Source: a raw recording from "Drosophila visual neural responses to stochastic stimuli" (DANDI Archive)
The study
The authors alter ion channel expression in single neuron types of the Drosophila optic lobe and ask how the timing of excitatory and inhibitory inputs to the direction-selective T4 and T5 cells relates to the speed tuning of motion detection. Tm3 is an excitatory medulla input to T4.

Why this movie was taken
It is one of many recordings from different flies, controls and manipulated, collected to measure response dynamics of individual cell types; this clip was not chosen for its content. A living female fly with RNAi against the potassium channel slowpoke in Tm3 was imaged by two-photon microscopy (930 nm). The single grey panel shows ArcLight, a voltage indicator that dims slightly on depolarisation. The clip runs 0 to 59.69 s, 195 frames about 0.31 s apart, each averaging 4 raw frames (frames 2206-2985 of 10060), assuming 13 Hz; the file header also says 3 Hz. Visual stimuli were used in the session, but those during this clip are not stored. Scale and orientation are unknown. Stored frames appear motion-corrected (black margins and jumps possible); smoothed by 1 px, fixed contrast, no bleaching correction. Voltage signals may be too small to see; horizontal stripes or uniform flicker are probably stray stimulus light.

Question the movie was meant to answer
Does ArcLight fluorescence in Tm3 neurons with slowpoke RNAi change during a session with visual stimuli, and if so where and when?

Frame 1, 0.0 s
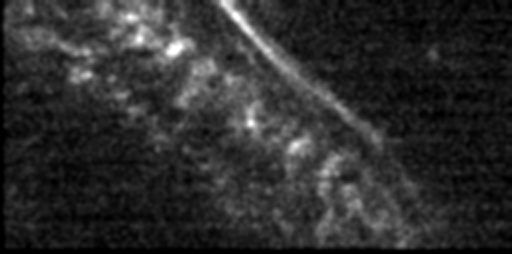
Tm3 neurons are columnar cells of the medulla, repeated across the visual map, and their membranes carry ArcLight here. In other work, Tm3 gathers signals from lamina cells such as L1 in the outer medulla, depolarises briefly when light increases, and passes a cholinergic, probably excitatory input to T4 dendrites in layer M10 (PMC5435463). T4 compares this excitation with differently timed inputs, including inhibition, to detect motion direction. Slowpoke is a calcium-activated potassium channel that normally helps repolarise the membrane, so its knockdown might prolong or reshape Tm3's responses and alter T4's speed tuning. Depolarisation should appear as a small dimming of the arbors.

The Tm3 processes form an oblique band of separate bright clumps joined by fainter neurites, consistent with arbors repeated column by column in one medulla layer, though this plane does not identify the layer. The brightest knots are probably varicosities or places where membrane is densely folded, rather than the most active cells, since resting brightness mainly reflects the amount of membrane and indicator. The smooth, straight strand alongside the band is too continuous to be an arbor; it could be a fibre bundle, a neuropil-edge sheath or a trachea. Faint, even stripes already cross the empty area beyond it, so the fly is probably viewing a lit screen. One frame cannot show whether any Tm3 cell is depolarised.

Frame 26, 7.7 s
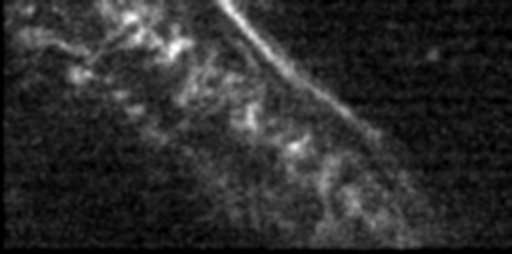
The fly's visual stimulus probably changes twice in these 7.7 s, yet the Tm3 arbors show no voltage response that the eye can pick out. Even stripes from stray screen light cross the field until about 2 s, give way to irregular, broad brightening and darkening of the whole background, and return at about 7.1 s. Evenly spaced stripes fit a display refreshing at constant brightness, whereas the irregular phase probably means the screen itself was fluctuating, so Tm3 may have been driven hardest between the striped periods.

As the stripes return, the arbors and the smooth strand dim together by several per cent in one frame at 7.4 s. Depolarisation could contribute, but the strand may not be Tm3 membrane, so an optical or movement effect is at least as likely.

Otherwise the clumps keep their places and roughly their brightness. The thin neurite joining the upper clumps and the outline of the midband knot vary from frame to frame about as much as photon noise predicts for unmoving arbors. Any effect of slowpoke knockdown on Tm3 repolarisation cannot be read from this interval.

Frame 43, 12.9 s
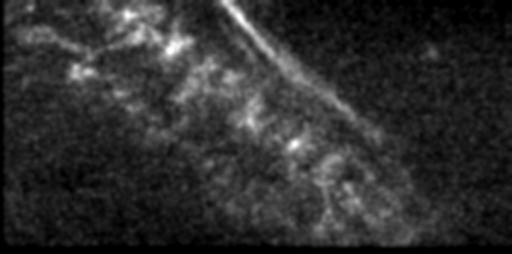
The fly's screen probably holds a steady brightness through most of this interval, and the Tm3 arbors may be very slightly dimmer for it. The even stripes persist until about 12 s, then give way to irregular whole-field changes by 12.3 s. In the first seconds after the stripes began, the midband arbors average roughly 2% below their level just before, and the strand falls about as much. A small depolarisation would dim ArcLight this way, but one such step, shared with a structure that may not be Tm3, cannot be assigned to voltage.

The main clumps persist in place. The midband knot looks elongated in some frames and compact in others, and fine neurites near the lower end of the band come and go, but these changes are no larger than photon noise would produce in a stationary arbor. They are therefore evidence neither of neurite growth nor of the brain repeatedly moving through the focal plane. Normal, prolonged or absent Tm3 responses under slowpoke knockdown all remain possible.

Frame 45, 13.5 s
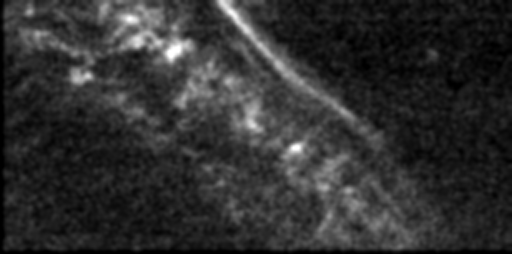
The Tm3 arbors show no recognisable voltage response in these 0.6 s, although the screen is probably fluctuating, since the even stripes are absent and the background changes unevenly from frame to frame. If Tm3 follows such rapid light changes, its responses would be brief and of both signs, and averaging over 0.3 s per frame would largely cancel them.

The picture shifts slightly within its plane, but the arbors and the strand keep their arrangement. The lower neurite seems to lose its fork and the strand to narrow, yet differences of this size arise from photon noise alone, and the strand's measured width shows no consistent narrowing. There is thus no need to invoke a change of focal depth.

The brightest clumps, including the compact knot midway along the band, persist without a clear dip. So short a stretch says nothing about whether slowpoke knockdown slows Tm3 repolarisation.

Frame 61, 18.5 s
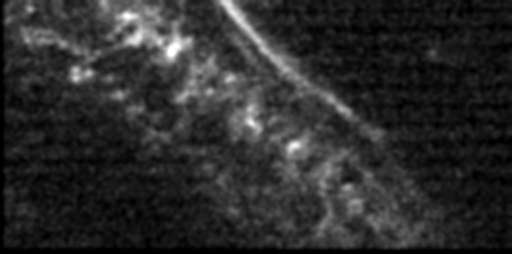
The fly probably passes from fluctuating to steady screen light at about 17.2 s, and the Tm3 arbors in the middle of the band dim slightly as it does. Even stripes return then and persist at 18.5 s, about 10 s after their previous onset at 7.1 s, which suggests a timed, repeating stimulus. Over the first 1.5 s of stripes the midband arbors average about 2% less than before, while the strand does not fall over the same short window.

This is the direction expected if Tm3 becomes more depolarised, for example if steady light after flicker leaves the membrane at a higher mean voltage, but that is a guess. The change is below what the eye can judge in one frame, and one transition cannot separate it from noise.

The faint inner arc and the two spots in the diffuse midband arbor at 18.5 s are no firmer than photon noise allows, so they need not be varicosities coming into focus or becoming active. A 2% shift gives no measure of how fast Tm3 repolarises without slowpoke.

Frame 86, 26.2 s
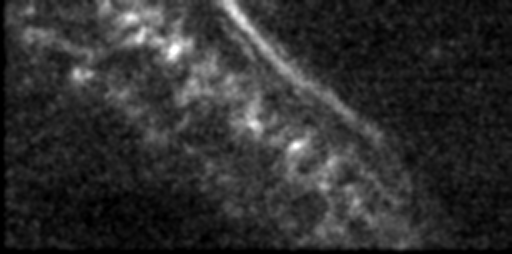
The Tm3 arbors recover a little as the steady light probably gives way to fluctuation. The even stripes stay strong until about 22.2 s and are gone by 22.5 s, lasting about 5 s, and irregular whole-field changes follow. Across that change the midband knot and the clump beyond it brighten by roughly 5 to 6%, and the diffuse arbor by about 2%, reversing the slight dimming of the striped period.

A return toward a less depolarised mean would brighten ArcLight in this way. Frame-to-frame noise in these clumps is nearly 4%, however, and a stimulus-linked movement could also produce it, so a Tm3 response is possible rather than shown. Since neither the stimulus nor a control is known, the speed of recovery cannot be read as an effect of losing slowpoke.

The strand runs alongside the arbors and continues faintly around the band's lower end, with a finer line along its inner side. That course makes a neuropil-edge sheath or layered fibre bundle plausible, though a trachea is still possible.

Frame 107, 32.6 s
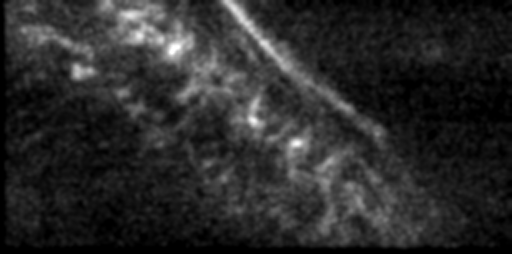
The midband Tm3 arbors dim slightly again as another period of probably steady light begins. Even stripes return at about 27.1 s, 10 s after the last onset, and end just after 32.0 s, giving 5 s with stripes alternating with 5 s of irregular light. The midband arbors fall by about 3% across this onset, as they did by 2 to 4% at 7.1 and 17.2 s. The strand falls by about 1%, and the upper clumps do not.

Three dips at the same phase make chance less likely. A small Tm3 depolarisation is the biologically interesting reading, and ArcLight loses roughly 35% for 100 mV in cultured cells (PMC3842285), so a few per cent could correspond to several millivolts if most of the labelled membrane responds. The strand's smaller dip warns that stimulus-linked movement may contribute.

The link between the upper clumps looks broken at 32.6 s, but single frames are too noisy to show a lost connection. With no control, the slowpoke effect stays unreadable.

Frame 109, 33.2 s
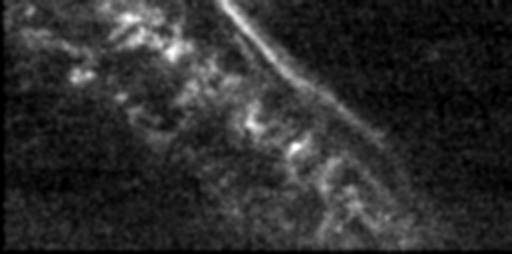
The Tm3 arbors show no recognisable voltage response over these 0.6 s, although the screen is probably fluctuating again now that the even stripes have stopped. Brief responses to rapid light changes would largely average out within each frame.

The neurite joining the upper clumps, which looked broken at 32.6 s, is traceable at 32.9 s and weak once more at 33.2 s. A neurite cannot break and rejoin this quickly, and such variation is what photon noise produces in a thin, dim process that has not moved. The same applies to the diffuse midband arbor, which seems to turn from branches into blobs, and to the shortened process of the neighbouring knot.

The faint arc on the inner side of the band becomes clear in one frame for the same reason; its repeated appearance suggests a stable Tm3 process near the limit of detection. The brightest knots keep roughly their brightness, so no shared depolarisation is evident and slowpoke's role cannot be judged.

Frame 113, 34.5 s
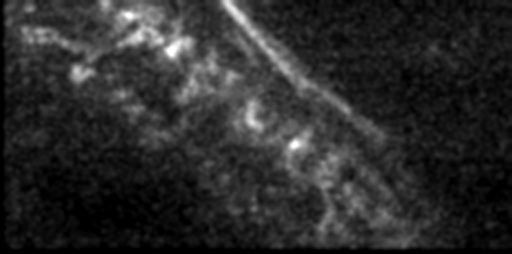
The Tm3 arbors show no convincing voltage event here, while the screen probably goes on fluctuating. The compact knot midway along the band is about 5% dimmer at 33.5 s and back by 33.8 s, but its brightness ordinarily varies by about 4% from frame to frame, so this is neither a recognisable depolarisation nor a sign of movement.

The knot's rounded and curved outlines, the neighbouring clump's crescent and the forked neurites at the lower end also change no more than noise would make them in unmoving arbors. The neurite joining the upper clumps is visible again at 34.5 s, as expected for a stable process.

Tm3 would be expected to respond to the light increments of such a stimulus, but those responses, with or without slowpoke, are faster than these averaged frames can follow. Without the stimulus record they cannot be lined up and averaged either, so repolarisation stays untested.

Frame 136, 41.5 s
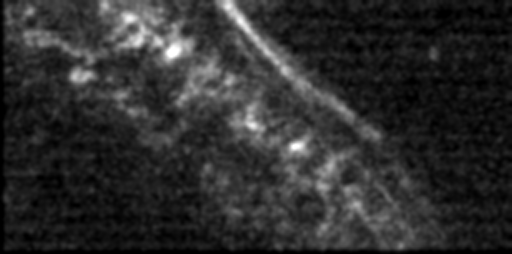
The fly's screen probably becomes steady again, and the Tm3 arbors briefly dim with it. The even stripes return at about 37.2 s and stay clear through 41.5 s, 10 s after the onset at 27.1 s, with irregular light in between. The clump beyond the midband knot and the strand are both low at 37.5 s. The knot is then about 5% dim at 38.2 s and 4% dim at 38.5 s, and normal again by 39.1 s with stripes still present.

Averaged over the first 2.5 s, the midband arbors fall by about 1.5% and the strand by about 2.4%. The direction repeats that of earlier onsets and would suit a small Tm3 depolarisation that fades under steady light. On this occasion the strand falls as much, so a movement or optical change tied to the stimulus is a serious alternative.

No large dip lasts for seconds, which argues against strong sustained depolarisation in these columns. Subtler slowing of repolarisation after slowpoke knockdown would be missed.

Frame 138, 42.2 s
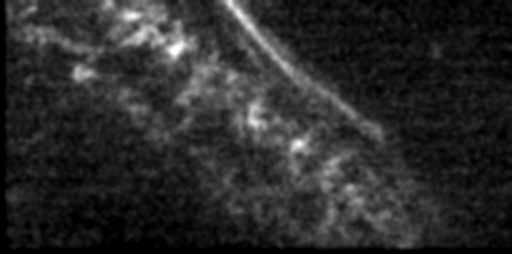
The Tm3 arbors show no recognisable voltage response as the period of probably steady light nears its end. The even stripes, clear at 41.5 s, are weaker by 42.2 s, yet the brightest clumps neither dim nor brighten together. If the screen is about to fluctuate, Tm3 could depolarise or hyperpolarise with each light change, but a small response of either sign would be hidden in so few frames.

The diffuse midband arbor loses its faint bridge and turns hazy at 42.2 s, the neighbouring knot looks hooked, and the forked neurites near the band's lower end break into grains. These changes are of the size photon noise gives in thin processes sampled for 0.3 s, so they do not show the tissue moving back and forth. The arrangement of arbors is unchanged, and slowpoke's effect cannot be judged.

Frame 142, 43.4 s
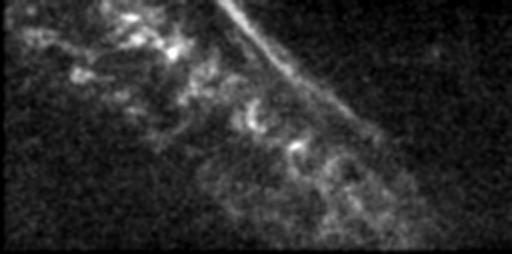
The fly's screen probably starts fluctuating again, and the Tm3 arbors show no recognisable response to the change. The even stripes are gone by 42.5 s, when a broad band of haze lifts both the neuropil and the empty area beyond the strand. The haze is stray light, since a signal from Tm3 would stay on its membrane, and similar irregular light has followed the earlier striped periods, so it marks the beginning of the fluctuating phase rather than a last change before quiet.

Recovery at this transition is slight: the midband clumps brighten by only about 1%, within noise. A brief Tm3 response to individual light increments, slowed by slowpoke knockdown or not, could still be missed.

The diffuse midband arbor and its neighbouring knot look sharper or softer from frame to frame because few photons are collected, not because different membrane must be in view. The strand has a fainter parallel line, which suits a layered sheath, a bundle or the walls of a trachea.

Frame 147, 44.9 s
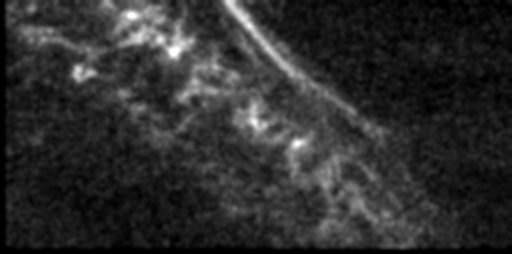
The Tm3 arbors show no recognisable voltage response while the fly's screen probably fluctuates. The even stripes are absent, but this is not a quiet period: the background brightens and darkens irregularly in broad bands, as at 44.3 s, so the visual input is probably changing faster than the frames can follow. Tm3 responses to such changes would be short and mixed in sign, and they leave no shared dip lasting a second or more.

The diffuse midband arbor looks hazy at 44.0–44.3 s and like an open mesh by 44.6–44.9 s. Its neighbouring knot and the neurites near the lower end change outline too, all by amounts that photon noise explains in a stationary arbor. The dark gaps between branches may simply be spaces within the arbor, and one noisy frame cannot show whether unlabelled cells fill them. With responses this brief, a change in repolarisation after slowpoke knockdown would not be visible.

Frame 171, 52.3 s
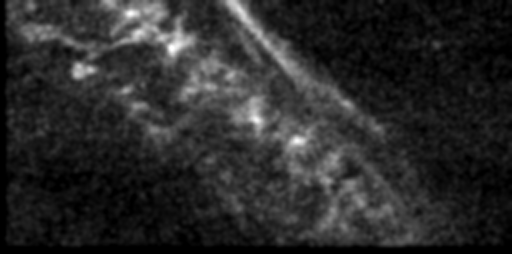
The midband Tm3 arbors again dim slightly as the fly's screen probably becomes steady. The even stripes are absent at 46.2 s, clear by 47.4 s, and gone again by 52.3 s. This fifth onset since the start keeps the 10 s rhythm, with 5 s of stripes alternating with 5 s of irregular light. The midband arbors fall by about 2.4% over the first 2.5 s and the strand by about 1.7%. Repetition makes a link to the stimulus convincing; whether the link is Tm3 voltage is not.

Later, at 50.8–51.1 s, the clump beyond the knot is about 8% dim, the knot several per cent dim, and the strand also low, nearly 7% at 50.8 s. All recover by 52.3 s. Because the strand shares the dip, movement or an optical change is at least as likely as depolarisation.

The strand has broadened slowly during the recording and some clumps have brightened, so focus is probably drifting over tens of seconds. Without a control, any slowing of repolarisation by slowpoke knockdown cannot be measured.

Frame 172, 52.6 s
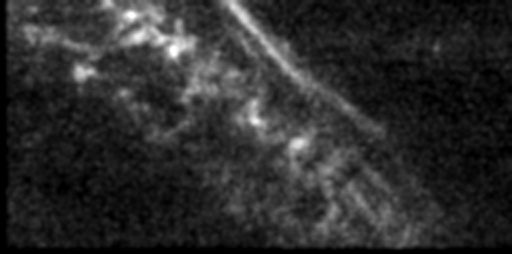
The Tm3 arbors show no recognisable voltage response just after the probably steady light ends; the screen has probably begun to fluctuate again. In this single 0.3 s step the inner arc's beads fade while a thin process beside them sharpens, the diffuse midband arbor merges into a patch, and the neurites near the band's lower end look straighter. Gains and losses side by side are not what a shared change in voltage would give, and they are no larger than photon noise produces from one frame to the next, so a new focal depth is not needed to explain them.

The midband clumps are somewhat brighter than late in the striped period, which fits their small fall and recovery in earlier cycles, but two frames cannot establish that. An after-response prolonged by slowpoke knockdown would be hidden at this sampling.

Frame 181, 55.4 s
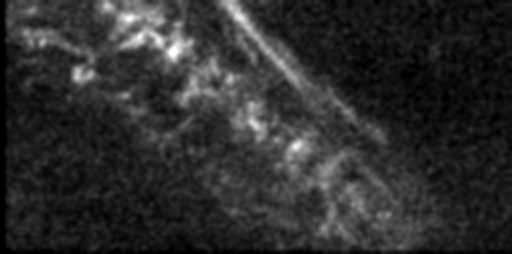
The Tm3 arbors show no shared voltage response while the fly's screen probably fluctuates. The even stripes do not return, but the irregular background shows that the interval is not a rest between stimuli. Tm3 is probably receiving rapid light changes, and its responses would mostly average out in these frames.

The core of the knot beside the diffuse midband arbor is about 11% dimmer at 55.4 s, more than its usual variation, while the upper clumps stay near their normal level. A local Tm3 depolarisation could do this, but the strand is also 4 to 5% low, so a small displacement or a chance fluctuation remains as likely.

The changing outlines of the knot and the diffuse arbor carry little information, because photon noise alone redraws processes this faint. A short line along the strand's inner side is visible here, as it was earlier, and is consistent with a layered sheath or bundle. A slowpoke effect on repolarisation cannot be separated from noise in one dip.

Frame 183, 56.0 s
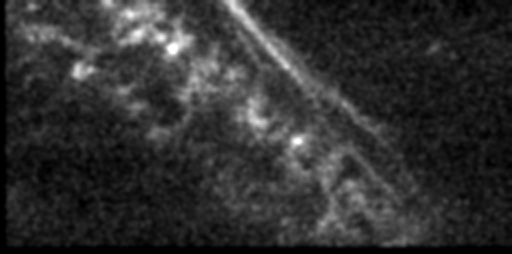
The Tm3 arbors still show no recognisable voltage response over these 0.6 s, with the screen probably still fluctuating. The knot that was dim at 55.4 s is back near its usual brightness by 56.0 s, so whatever dimmed it passed within a second. That would suit a brief depolarisation but equally a chance fluctuation or slight displacement, and the picture does shift a little within its plane at 56.0 s.

The inner arc is traceable to the midband arbor at 56.0 s, as at 16.0 s. It is probably a stable side branch of these arbors that lies near the detection limit, rather than one moving in and out of focus. The line inside the strand is visible again, which supports layers. Even stripes remain absent, and the 10 s rhythm makes another steady period nearly due. With no repeat of the same light change to average, this interval says little about slowpoke's effect on repolarisation.

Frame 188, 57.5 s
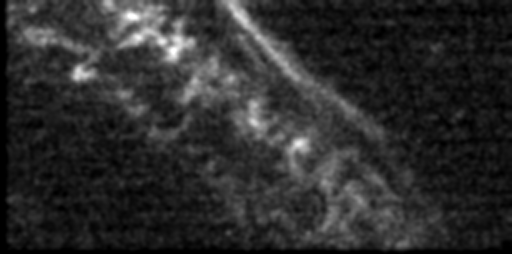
The fly's screen probably turns steady again, and the midband Tm3 arbors dim as it does. The even stripes return at 57.2 s and are clear at 57.5 s, 10 s after the last onset, as the rhythm predicted. At 57.5 s the knot beside the diffuse midband arbor is about 11% below its recent level and the diffuse arbor about 5%, while the upper clumps fall only 2 to 3%.

This is the clip's strongest candidate so far for a local Tm3 depolarisation: it comes at the phase where the midband arbors dimmed by a few per cent in each earlier cycle. The strand is about 5% low in the same frame, however, so a movement or optical effect tied to the stimulus could account for part of it.

The knot's hook, cross and L shapes before the onset are within photon noise and do not point to a focal shift. Two striped frames are too few to judge whether slowpoke knockdown prolongs a response.

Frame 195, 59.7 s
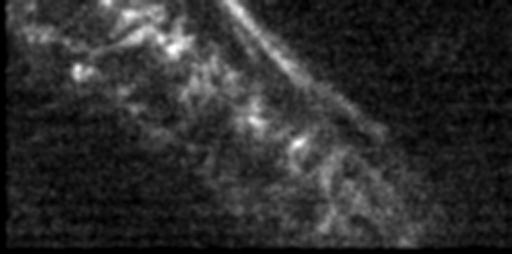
The probably steady light continues to the end, and the knot's dip at its start proves brief. The knot is still about 11% dim at 57.8 s, about 4% at 58.2 s, and bright again by 59.1 s with stripes present, so at least two frames were affected but no dip outlasted a second. The stripes persist to 59.7 s, though less strongly.

Across the clip, the midband Tm3 arbors average about 2% dimmer in the striped periods than in the irregular light between them. They fall at all six onsets seen, most in the first second or two, and then creep back. The upper clumps show no such difference and the strand about half of it. A small depolarisation in some Tm3 columns is a reasonable guess, but stimulus-linked movement is not excluded.

The shifting outlines of single processes are mostly photon noise over a slow drift in focus. The arbors, the link between the upper clumps and the inner arc stay in place throughout. No large, lasting dimming occurs, and any slowpoke effect on repolarisation is unresolved.

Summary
Tm3 neurons are columnar medulla cells. In other work they depolarise briefly to light increments and excite T4, which compares this with other inputs to detect motion direction (PMC5435463). Slowpoke helps repolarise membranes, so its knockdown might prolong Tm3 responses; ArcLight should report depolarisation as slight dimming. Here the Tm3 arbors formed a stable oblique band from 0 to 59.7 s. The fly probably saw a repeating 10 s stimulus. Even stripes from stray screen light ran from 0 to about 2 s, 7 to 12, 17 to 22, 27 to 32, 37 to 42, 47 to 52 s, and from 57 s on; between them the whole background fluctuated irregularly. The stripes probably mark steady light and the gaps a fluctuating screen. The midband arbors averaged about 2% dimmer during stripes. Fine processes changed outline from frame to frame about as much as photon noise predicts, over a slow drift in focus.

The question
Partly. By eye there is no clear ArcLight change, but measurement finds a small, repeated one. The midband arbors dimmed at each of six stripe onsets (7.1, 17.2, 27.1, 37.2, 47.2 and 57.2 s) by about 1.5 to 4%, most in the first second or two, and then crept back. The upper clumps did not follow, and the smooth strand dimmed about half as much on average. The dimming scaled with membrane brightness, so added stray light does not explain it. It could be a depolarisation of several millivolts in some columns, given ArcLight's size in cultured cells (PMC3842285), but stimulus-linked movement is not excluded because the strand shares part of it. Larger local dips, such as the knot's 11% at 57.5–57.8 s, lasted under a second. No large depolarisation lasting seconds was shared across the band. Two control flies showed no clear 10 s rhythm in brightness, and another slowpoke fly showed one mostly in the opposite direction. The movie therefore does not show whether slowpoke knockdown prolongs Tm3 responses.

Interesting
1. Part of the band dims with the stimulus phase while the upper clumps do not. Columns viewing different parts of the screen, or different layers of Tm3 arbor, might respond differently. A link to the stimulus is likely; a voltage origin is uncertain. The stimulus record, a voltage-insensitive marker and unaveraged frames would decide.

2. The smooth strand has a persistent parallel line along its inner side and follows the arbor band. It could be a layered glial sheath or fibre bundle at the neuropil edge, or a trachea's walls. Layering is fairly likely, identity uncertain. Glial and tracheal markers, with a z-stack, would test this.

3. Thin neurites link clumps: the upper link and the inner arc vanish in single frames but persist when about 10 s are averaged, in every part of the clip. They could be side branches spanning neighbouring columns, or overlapping processes of separate cells. Stable links are likely; their cellular origin is a guess. Sparse multicolour labelling or connectome tracing could decide.

